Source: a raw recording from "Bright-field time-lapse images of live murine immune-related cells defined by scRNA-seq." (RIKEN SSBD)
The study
The depositors filmed single live mouse cells without labels, then isolated each with an automated cell picker and assigned its type by single-cell RNA sequencing. One set covers three cell lines (T cell, leukemia, hematopoietic progenitor), apparently imaged as a mixture (inferred from the file name); the other covers primary CD4+ T, CD8+ T and B cells from blood.

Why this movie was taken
It is one of many recordings in a collection pairing the appearance of a live cell with its sequenced type; it was not chosen for an event. This cell was typed as the T cell line. No treatment or control is recorded; medium, temperature and substrate are unknown. Bright field, Nikon Ti2-E, 20x objective, one focal plane; there is no reporter, and grey levels depend on optical contrast and focus. 30 frames, 1 min apart, 0 to 29 min. The field is a 32 x 32 µm crop, apparently re-centred on the cell in each frame (inferred), so travel across the dish cannot be read. Frames of 100 x 100 px were enlarged 4x (0.08 µm per pixel as shown), with fixed contrast; none were dropped or averaged.

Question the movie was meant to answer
What do the outline, size and internal texture of this unlabelled cell look like over 29 min, and do they change?

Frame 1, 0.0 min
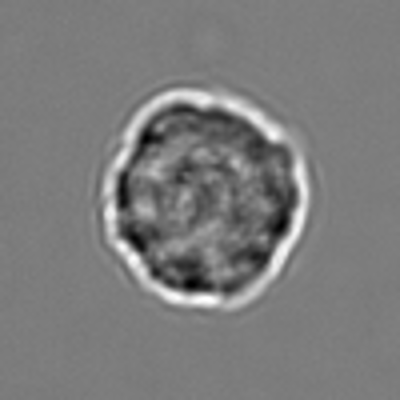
This is a single cell of a mouse T cell line, later identified by its RNA. A T cell is a large nucleus wrapped in a thin shell of cytoplasm holding mitochondria, vesicles and the centrosome. Beneath its plasma membrane, an actin-myosin cortex pulls the cell round, while membrane held in folds and microvilli lets the outline bulge or spread without new surface being made. When a T cell polarises, actin pushes out a front and myosin gathers a rear; without that, cortical tension keeps it near spherical. With no stimulus recorded, the movie asks how steady this resting balance is over 29 min.

At the start the cell is rounded and unpolarised, with no leading edge or trailing uropod. It is about 16 to 18 µm across including its refractive rim, much larger than typical resting blood T cells and in keeping with a growing, cycling line. The continuous, sharp edge suggests an intact membrane. Its shallow lobes and notches suggest uneven cortical tension or low bulges, though one frame cannot show whether they move. The interior is granular, with dark patches mostly near the periphery, probably organelles and cortical folds; no nuclear border can be traced with confidence, and focus affects these tones.

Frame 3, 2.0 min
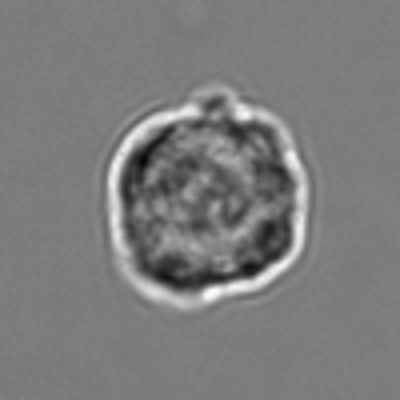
The cell's cortex is actively remodelling, so the lobes of the first frame were moving features rather than fixed shape. By 1 min one side has pushed out a broad, low bulge. By 2 min a narrow knob, about 3 to 4 µm wide and 2 µm high, stands on roughly the same side while the neighbouring edge has smoothed. The bulge may have narrowed into the knob, but at one frame per minute, and with possible cell rotation, they could be separate protrusions.

The knob is probably a bleb: myosin pressurises the cytoplasm, and membrane balloons where the cortex is weak or detached. In other cells blebs swell within tens of seconds and retract over a minute or two, which fits this pace. A small actin-driven ruffle or an attached vesicle remains possible. The cell body stays about 16 µm across with a continuous edge, so there is no sign of swelling or lysis, and no stable front or rear has formed. The internal granules are rearranged too, through organelle movement, cell rotation or focus.

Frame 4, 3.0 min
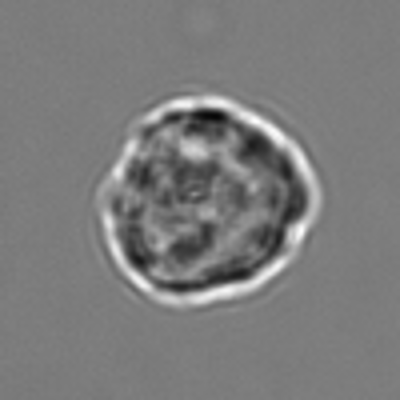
The knob has gone within a minute, and the cell now bulges in two other places, so its cortex is probably weakening and recovering in one patch after another. The knob's site is a smooth, continuous edge, which supports a bleb that the cortex re-formed under and pulled back in, and weakens the attached-vesicle idea. Rotation of the knob out of view is still possible.

One flank now swells as a broad, low bulge ending at a notch, and a small, faint-rimmed protrusion stands on the opposite flank. Inside the broad bulge, a thin arc sets off a dark crescent of peripheral cytoplasm. It could be old cortex left behind as membrane lifted away, but a nuclear edge or fold would look similar. The cell is now nearly 18 µm across through the two bulges and about 17 µm the other way. This probably reflects redistributed cytoplasm or slight flattening, since volume cannot be read from one plane. Opposed bulges give it no single front.

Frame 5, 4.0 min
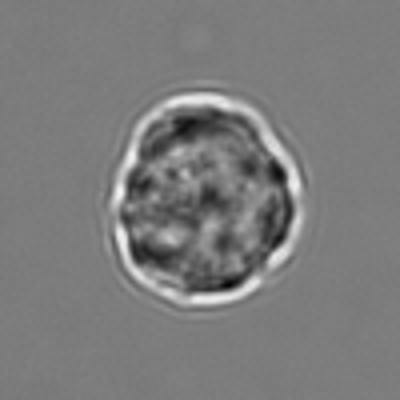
The cell draws in both opposed bulges and swells at a pole between them, so its weakest patch of cortex has probably moved again. The small protrusion has flattened into the edge, and the broad bulge survives only as a low rise. Across that axis the cell narrows from about 18 to 15.5 µm, while its other axis stays near 17 µm. A broad dome about 10 µm wide now caps that pole, set off by shallow dips on both flanks.

Recovering cortex probably squeezed cytoplasm toward the yielding pole, though the cell may instead have rotated and carried the old bulge there. The smaller projected area need not mean lost volume, since the cell could have grown taller.

Under the dome, a dark crescent and fine arcs separate the edge from the granular interior, as in the earlier bulge. That fits peripheral cytoplasm filling a bulge, but does not identify the arcs as old cortex. One dome could be an early front; only persistence would show polarity.

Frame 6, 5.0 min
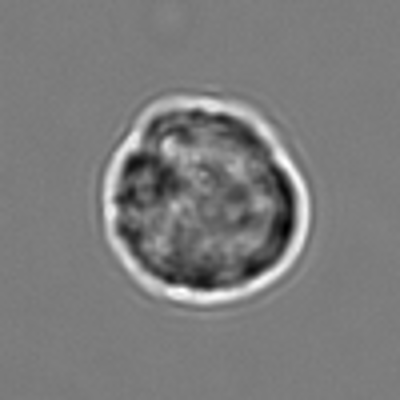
The cell relaxes back toward a rounder outline as both flanks swell beside the dome, so pressure is probably being shared among several yielding patches of cortex instead of feeding one front. It widens from about 15.5 to 16.5 µm while its long axis stays near 17 µm, and the notch on the lower flank smooths out.

The dome has flattened slightly but persists between two notches, outlasting the knob. The notches probably mark cortex that is still attached or contracting more strongly, with softer membrane bulging on either side. A slow bleb or an early front both remain possible, though the swelling flanks argue against a dominant front.

A dark crescent now lines the newly bulged flank, while the one beneath the dome has broken up. Similar dark patches run along the smooth lower edge, so crescents need not mark fresh bulges; a steeply sloping surface would darken the edge in the same way. The granules are too rearranged to follow individually.

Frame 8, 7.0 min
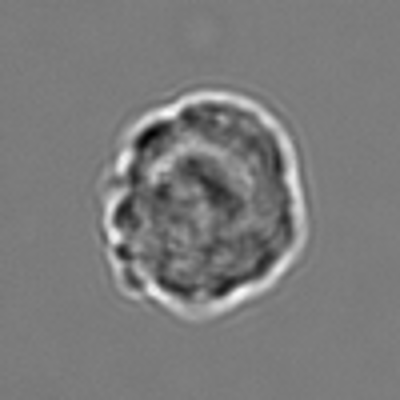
The cell passes through a brief, rounder state and then concentrates its cortical activity on one flank. By 6 min the dome and its notches have flattened into a slightly angular outline about 16.5 µm across, which argues against the dome being an established front. By 7 min one flank has broken into a row of small lobes, each roughly 2 to 3 µm across, separated by sharp indentations.

They are probably clustered blebs, where a contracting cortex yields at several neighbouring weak points. Actin ruffles, or rotation bringing an already folded face into profile, could look similar. A new broad bulge caps the adjacent pole and the cell lengthens to about 18 µm while staying near 16 µm wide. Its projected area therefore rises by about a tenth, so besides any shift of cytoplasm the cell has probably flattened or turned a broader face to view; swelling cannot be excluded from one plane. Clustered blebs can accompany apoptosis, but this brief burst alone does not show it.

Inside, a pale arc about 8 µm across now borders a darker region. It may be a nuclear edge or fold, or a change of focus.

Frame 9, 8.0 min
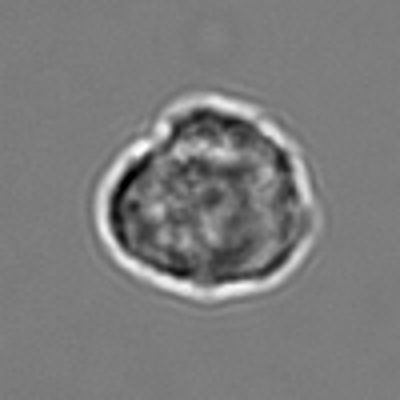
The cell resolves its cluster of blebs within a minute, and the flank that carried them now swells as one smooth, broad bulge. The small lobes probably merged as the cortex between them yielded, or retracted before fresh cytoplasm pushed the flank out; one frame per minute cannot separate these, and rotation could also hide the lobes. Their loss, with the edge still continuous, weakens the apoptosis reading.

The long axis has switched: the cell widens across this flank from about 16 to 18 µm and shortens the other way from about 18 to 16.5 µm, which fits cytoplasm being redistributed. The polar bulge persists but narrows to a cap about 8 µm wide, with a sharp notch beside the swollen flank where the cortex probably holds or contracts. A small, faint-rimmed protrusion appears on the opposite flank, so no single front dominates.

A thick dark crescent lines the new bulge, as in earlier ones. The pale arc has broken into patches, so it was not a stable nuclear outline in this view.

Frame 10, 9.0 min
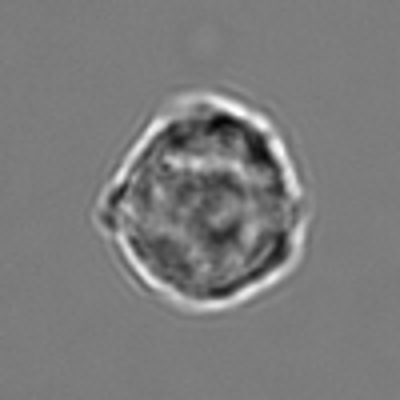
The cell pulls in most of its broad flank bulge within a minute, so its cortex there has probably re-formed and contracted. What remains is a pointed knob about 4 µm wide and 1.5 µm high on an otherwise straightened edge. It could be the unretracted tip of the old bulge or a new bleb at a local weak spot. The thick crescent has gone with the bulge, leaving dark material on that flank only in the knob.

Without the knob the cell narrows from about 18 to 15 µm across this axis and lengthens from 16.5 to 17.5 µm the other way. The lower part of the opposite flank now swells, with a dark crescent and a fine parallel arc inside, suggesting that pressure has found another yielding patch.

The faint-rimmed protrusion and a pale band beneath the polar cap keep roughly the same positions as a minute ago. The granules around them do not match the previous minute, however, so rotation is still possible. The band may be a nuclear edge or fold; no stable front has formed.

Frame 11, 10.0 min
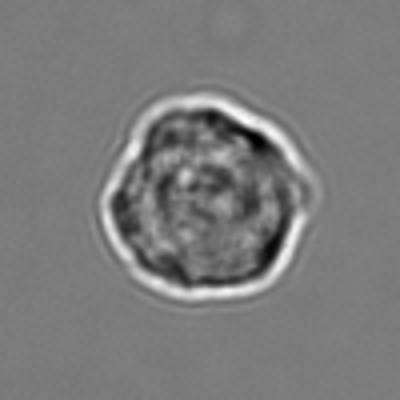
The cell pulls in its pointed knob within a minute and evens out its outline, so the cortex has probably re-formed there too. The site is now a smooth, rounded edge lined by dark patches, which fits a bleb, or the tip of the earlier bulge, draining back into the body. The neighbouring shoulder of the polar cap swells outward above a shallow notch, while the lower opposite flank flattens and its inner arc disappears. Pressure has probably shifted again, leaving the body about 16 µm across both ways.

The faint-rimmed protrusion on that opposite flank behaves differently: it has lasted since 8 min and is now larger, about 3 to 4 µm wide and 1 µm high. It could be a slow bleb, a thin actin ruffle or an attached vesicle; its small size argues against an established front.

The pale band has broken up, and dark patches now partly ring the centre. They might outline the nucleus, but the thicker rim suggests a small focus change, so the pattern is not firm evidence.

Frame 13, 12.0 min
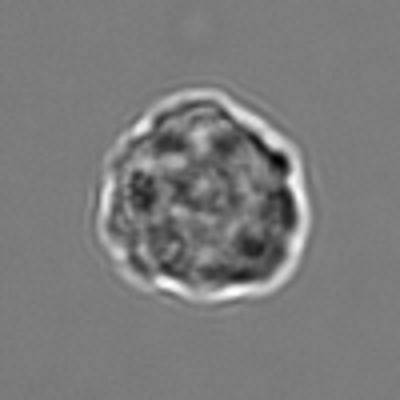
The cell smooths out by 11 min, then yields at several patches around its circumference by 12 min, so its cortex has probably gone through another cycle of recovery and scattered weakening, as between 6 and 7 min. The faint-rimmed protrusion that had lasted since 8 min is gone by 11 min, leaving a smooth flank. A slow bleb or ruffle drawn back in fits best; an attached vesicle now seems less likely, though rotation could hide one.

By 12 min that flank carries a small, dark-filled lobe beside a sharp notch, while a dome about 5 to 6 µm wide rises at the nearby pole and low, faint-rimmed lobes line the opposite side. Fine arcs again lie beneath the dome. The body measures about 17 µm both ways, slightly broader than at 11 min, which could reflect flattening; the thinner, uneven rim also suggests a focus change. No front dominates.

The dark central ring broke up by 11 min, so it was not a stable nuclear outline. Dark clumps about 2 µm across may be organelle clusters or surface folds.

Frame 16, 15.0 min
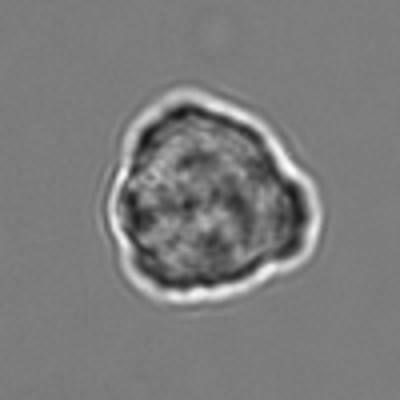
The cell runs another bleb-like cycle, and by the end its cortex yields mainly at one flank. By 13 min the polar dome has grown into a cap about 7 µm wide, with small lobes scalloping the adjacent flank, and the cell lengthens to about 18 to 19 µm. By 14 min the cap has been drawn in and the body is rounder, about 16 to 17 µm. The formerly scalloped side now has a faint, layered rim, possibly collapsing folds or thin ruffles above or below focus.

A small point on the opposite flank at 14 min probably grows into the lobe there at 15 min, about 7 to 8 µm wide and 2 µm high. Notches on both sides suggest that firmer cortex borders a yielding patch. A dark line follows the lobe's edge, but it runs along most of the rest of the outline too, so it does not show what fills the lobe.

Two blunter corners make the cell roughly three-sided, so it has no clear front and rear. The lobe could be early actin-driven spreading; persistence would test that. The edge remains continuous, with no sign of lysis.

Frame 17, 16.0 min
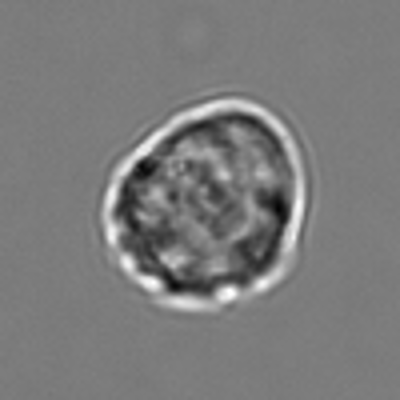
The cell takes in the flank lobe within a minute, so its cortex there has probably re-formed and contracted, which favours a bleb over the lasting actin-driven spreading considered at 15 min. The flank is now a smooth curve with a compact dark patch just inside the edge, perhaps membrane or cortex folded in as the lobe retracted. Rotation could also have turned the lobe out of profile.

The three-sided shape is lost as well: a broad, smooth dome now spans the upper pole and adjoining flank, while the opposite, lower margin breaks into low, faint-rimmed lobes separated by bright indentations. The largest is about 5 µm wide and less than 1 µm high. These are probably small blebs or cortical folds.

The cell has become an oval, about 18 µm along the axis from smooth dome to crinkled margin and 15.5 µm across it. A smooth end facing a crinkled one along the long axis resembles a front and rear, but one frame cannot establish polarity. Projected area falls by only about 3%, so shrinkage is not evident. A short pale arc inside may be a nuclear edge or fold.

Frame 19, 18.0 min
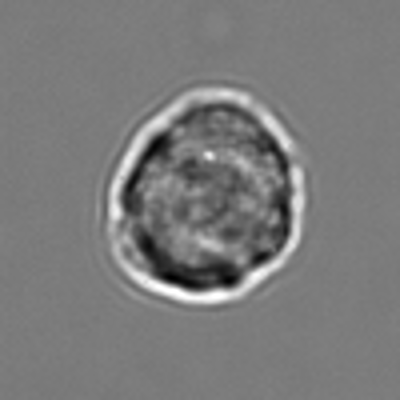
The cell first evens out its tension, then yields at a new flank, so the smooth and crinkled sides seen at 16 min were not lasting polarity. By 17 min the lower lobes have merged into a nearly continuous edge, and a faint-rimmed point about 1 µm high stands on one flank. By 18 min that point is gone, leaving a small break in the rim, as expected of a short-lived bleb or ruffle.

A low bulge about 5 µm wide now occupies the opposite lower flank. Inside it, a pale, granular pocket separates the membrane from a dark inner band about 3 to 4 µm from the edge. This is probably a bleb lifted off older cortex, though a fold would look similar. The band continues beneath the smooth lower edge, so it is not confined to the bulge.

The upper pole narrows to a cap, but the body stays about 16 by 17 µm. Pale arcs partly frame a centre about 8 µm across, possibly the nucleus; the new bright dot above it may be a vesicle, droplet or fold.

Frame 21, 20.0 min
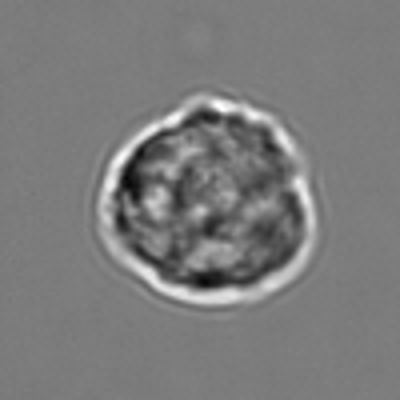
The cell reabsorbs the lower-flank bulge and yields on the opposite side, so its cortical cycling continues. By 19 min the pale pocket and its dark inner band have gone, leaving a smooth edge; this fits a bleb whose membrane regained a cortex, though rotation could hide it. Meanwhile the upper pole sharpens to a point, making the cell about 18.5 µm long, and the opposite flank draws inward between two corners, the lower one a faint-rimmed lobe.

By 20 min that lobe has probably spread into the broad, smooth bulge now on the lower flank, bounded above by a notch where cortex may still hold. The polar point has blunted into a low, dark-filled knob, so it has not become a front. The cell widens from about 16.5 to 17.5 µm as its longest span shortens from 18.5 to 17.5 µm. Its projected area hardly changes, so cytoplasm has probably moved from the drawn-in pole to the flank, with no sign of swelling.

The bright dot is lost by 19 min. By 20 min pale patches 2 to 4 µm across break up the arcs, weakening their reading as a nuclear outline; vesicles, folds or focus could produce them.

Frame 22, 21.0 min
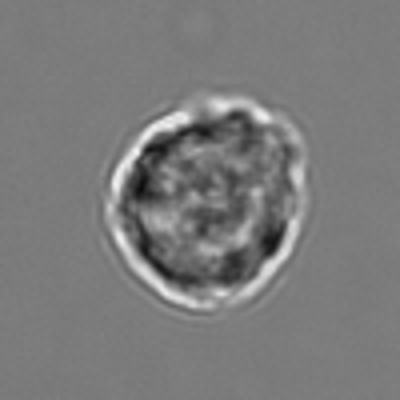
The cell draws in the broad lower-flank bulge within a minute and yields just above it, so the weakest patch of cortex has probably shifted across the notch that bounded that bulge. The old site is now a nearly straight, slanting edge with a compact dark clump about 2 µm across behind it. This fits a cortex that has re-formed and contracted, crowding cytoplasm or folding membrane there. The shoulder above swells into a low, faint-rimmed bulge about 6 to 7 µm wide. The polar knob has flattened too, leaving a small break in the rim, so it was another short-lived bleb or ruffle.

The cell narrows from about 17.5 to 16 µm and stays near 17 µm long, so its projected area falls by about 6%. The new bulge in profile does not make up for the one withdrawn; the cell has probably grown taller or bulged out of view, since a real loss of volume this fast is less likely.

A pale, curved band now partly borders the granular centre. It may be a nuclear edge, but similar arcs have not lasted, and rotation or focus could produce it.

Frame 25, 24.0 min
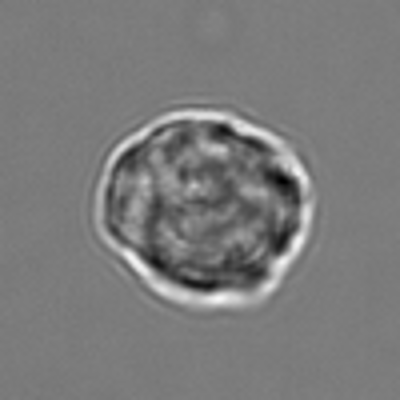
The cell holds one bulge at its lower pole for about two minutes while its cortex yields on a neighbouring flank. By 22 min the upper side has smoothed and the lower pole swells beyond a sharp step on one flank. By 23 min the step is a deeper notch, with a weaker dip opposite. Firm or contracting cortex probably bounds the bulge; a cleavage furrow seems unlikely, because the notch eases by 24 min. Its persistence on the same side suggests that the cell is not rolling far over these minutes, although the granules cannot be matched to confirm it.

By 24 min the flank beyond the weaker dip swells about 9 to 10 µm wide. Inside, a pale granular pocket lies outside a dark band, about 4 to 5 µm from the outer edge, as in the 18 min bulge but deeper. This could be cytoplasm filling a bleb beyond old cortex, though a fold or nuclear edge would look the same. The long axis had already swung across the cell by 22 min, to about 17 by 16.5 µm, and becomes clearer by 24 min, at about 18 by 15.5 µm. Projected area stays within 5%, so cytoplasm is probably redistributed without evident swelling. The earlier pale central band has not lasted as a stable nuclear outline.

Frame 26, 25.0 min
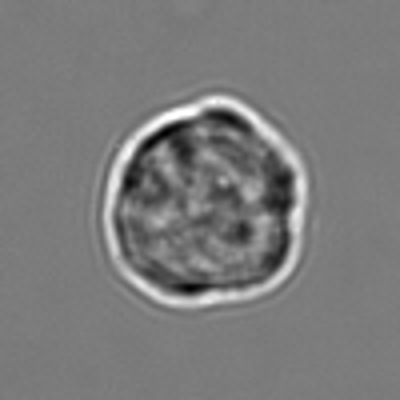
The cell draws in the flank bulge within a minute and yields at its upper pole, so weak cortex has probably shifted again. The flank is now a smooth curve, and its pale pocket and inner dark band have gone. This fits a bleb whose membrane regained a contracting cortex, and makes a lasting nuclear edge less likely as the source of that band; rotation could also have hidden it.

At the upper pole a low knob, about 4 to 5 µm wide and 1 µm high, rises beside a sharp notch, with a dark crescent and fine arcs beneath it. It is probably a new bleb, though a small ruffle could look the same. The lower corner rounds outward where a notch had been, leaving a small dent above it. A dark crescent also underlies the smooth upper flank, so crescents do not mark bulges specifically.

The long axis switches back, from about 18 by 15.5 µm to 16 by 17 µm, again suggesting redistributed cytoplasm without evident volume change.

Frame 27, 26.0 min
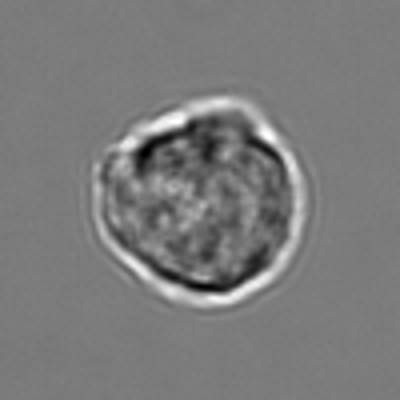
The cell keeps its upper-pole bleb and lets it widen while yielding at a second patch, so its cortex is probably weak at two separated sites at once. The low knob of 25 min has become a cap about 6 µm wide, and a faint-rimmed bulge about 5 µm wide now stands on the flank to its left. Between them the edge has flattened, as if firm cortex still holds there.

A dark inner band runs beneath that flat stretch but breaks off at both bulges, which contain paler, granular material. This fits cytoplasm flowing out through gaps in the cortex, although thinner, gently sloping bulges or thin ruffles would also lose the dark edge.

The opposite lower corner draws in to a slanting edge backed by a dark clump, and the dent above it smooths out, so contraction there may have helped push cytoplasm across. The cell widens from about 16 to 17 µm and stays near 17 µm long, yet its projected area is nearly unchanged because the corner has drawn in. That favours redistribution over spreading or swelling. No single front has formed.

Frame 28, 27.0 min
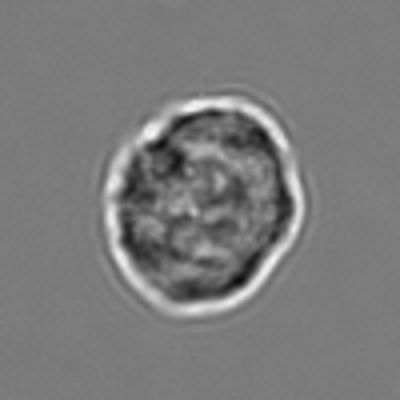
The cell draws in its left-flank bulge while the upper-pole bleb broadens, so cortex has probably recovered at one weak site as the other relaxes. The flank is now a steeper, nearly continuous edge lined by dark patches. The upper cap has spread into a smooth dome about 9 to 10 µm wide, with a shallow notch on its left shoulder where cortex may still hold.

Just inside that notch, the dark band of 26 min has given way to a dark-rimmed, paler spot about 3 µm across. It could be membrane folded in as the bulge retracted, or a vesicle; one focal plane cannot separate them.

The lower pole also rounds outward, while the lower right edge straightens over a dark band, probably contracted cortex. The cell narrows from about 17 to 16 µm and lengthens from 17 to about 18 µm with hardly any change in projected area, as expected if cytoplasm moves from the flanks to the poles. With both poles full, no single front has formed.

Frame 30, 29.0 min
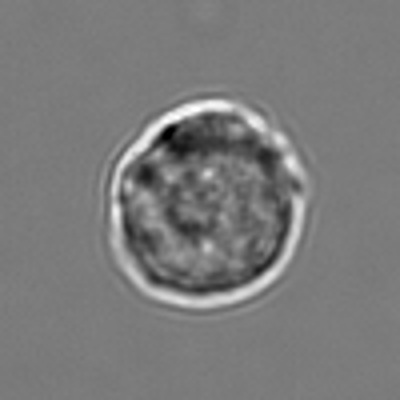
The cell first evens out its cortical tension, then yields again around its upper pole, ending the movie still cycling. By 28 min both full poles have been drawn in and the body is nearly round, about 16 by 17 µm, with only a shallow dent low on the left and a small break in the rim at upper right. The dark-rimmed spot is no longer at its place. A larger pale granular patch, about 4 µm across and bordered by a dark streak, now lies nearer the upper pole; it could be the same structure carried round, a separate fold, or a change of focus, so the spot's nature stays open.

By 29 min the dent has smoothed, and a cap about 10 µm wide rises at the upper pole. A dark band lies about 3 µm beneath its edge, as in the 18 min bulge, possibly old cortex beneath a bleb; a fold or nuclear edge remains possible. Small, faint-rimmed lobes scallop the adjoining right flank, probably clustered blebs or ruffles, while the lower half stays smooth.

Over 29 min the outline and texture kept changing. The last frame's projected area is about 8% below the first, but that lies within the minute-to-minute scatter and there is no steady decline. No lasting front, division or visible lysis occurred.

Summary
A T cell keeps its shape through a balance: the actin-myosin cortex contracts around pressurised cytoplasm, while folded membrane allows local bulging. Where the cortex weakens or detaches, membrane probably balloons as a bleb, then a new cortex forms and pulls it back. No cortex or myosin was labelled, so this mechanism is inferred from shape and pace. In cytotoxic T cells with reduced Arp3, blebs about 3 µm wide grow in about 19 s and retract in about 32 s (PMC7028084). The small lobes here fit that size, but at one frame per minute whole blebs can come and go unseen. The 7 to 10 µm bulges are larger and could partly be the cell deforming or turning.

The cell began rounded with shallow lobes (0 min). A knob rose by 2 min and was gone by 3 min, as opposed bulges appeared elsewhere. A cluster of small lobes at 7 min gave way to one broad bulge at 8 min. The large flank lobe at 15 min was gone at 16 min, when the cell was briefly oval. Some bulges lasted longer, including a faint-rimmed protrusion (8 to 10 min), a lower-pole bulge (22 to 24 min) and an upper-pole bleb (25 to 27 min). Nearly round states came between bursts (6, 11 and 28 min), and a new cap rose at 29 min. No lasting front, division or visible lysis occurred.

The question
The movie answers this clearly for outline, and partly for size and texture. The outline is rounded but irregular and changes nearly every minute: shallowly lobed at 0 min, scalloped on one flank at 7 min, three-sided at 15 min, nearly round at 28 min, capped and partly scalloped at 29 min. The cell spans about 15 to 19 µm. Its projected area averages about 213 µm², scatters by about 3% and shows no significant trend; volume cannot be measured from one plane. The interior stays granular, but its pattern is hardly recognisable from one minute to the next, whereas a smooth, round leukemia-line cell in the same collection keeps much of its pattern. Organelle movement, rotation and focus cannot be separated, and no stable nuclear border can be traced. Two other cells typed to this T line, from the same plate, are smaller (about 15 µm) but also change outline nearly every minute; a third, from another plate, looks different, so this is not yet a type signature.

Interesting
1. Retraction in one place often accompanies bulging in another (3 to 4, 20 to 21, 25 to 26 min). Shared pressure could couple these sites, but projected area fell by about 9% and 6% in the first two, so bulges in view did not fully replace those withdrawn; the cell may have grown taller. Rotation could mimic part of it. Imaging membrane and F-actin in three dimensions every few seconds, with and without a myosin or ROCK inhibitor, would test it.

2. A dark band lies about 3 to 5 µm inside some bulges (18, 24 and 29 min). It could be old cortex left beneath a bleb, but across the movie darkness at this depth is no commoner under bulges than elsewhere, so confidence is low; a fold or nuclear edge is as possible. Confocal imaging of F-actin, membrane and DNA would separate these.

3. Bulging returns repeatedly to the upper pole (including 4, 7, 9, 13, 16 to 19, 27 and 29 min). On average the outline there stands about 0.2 µm out, and the neighbouring upper left flank about 0.3 µm in, more than expected if shapes were oriented at random. This could reflect a persistently weak cortex or a hidden polarity, but the effect is small, rotation is untracked and bulges also form elsewhere. Marking the centrosome and ezrin-family linkers, and mapping bulges across many cells, would show whether the site is truly favoured.

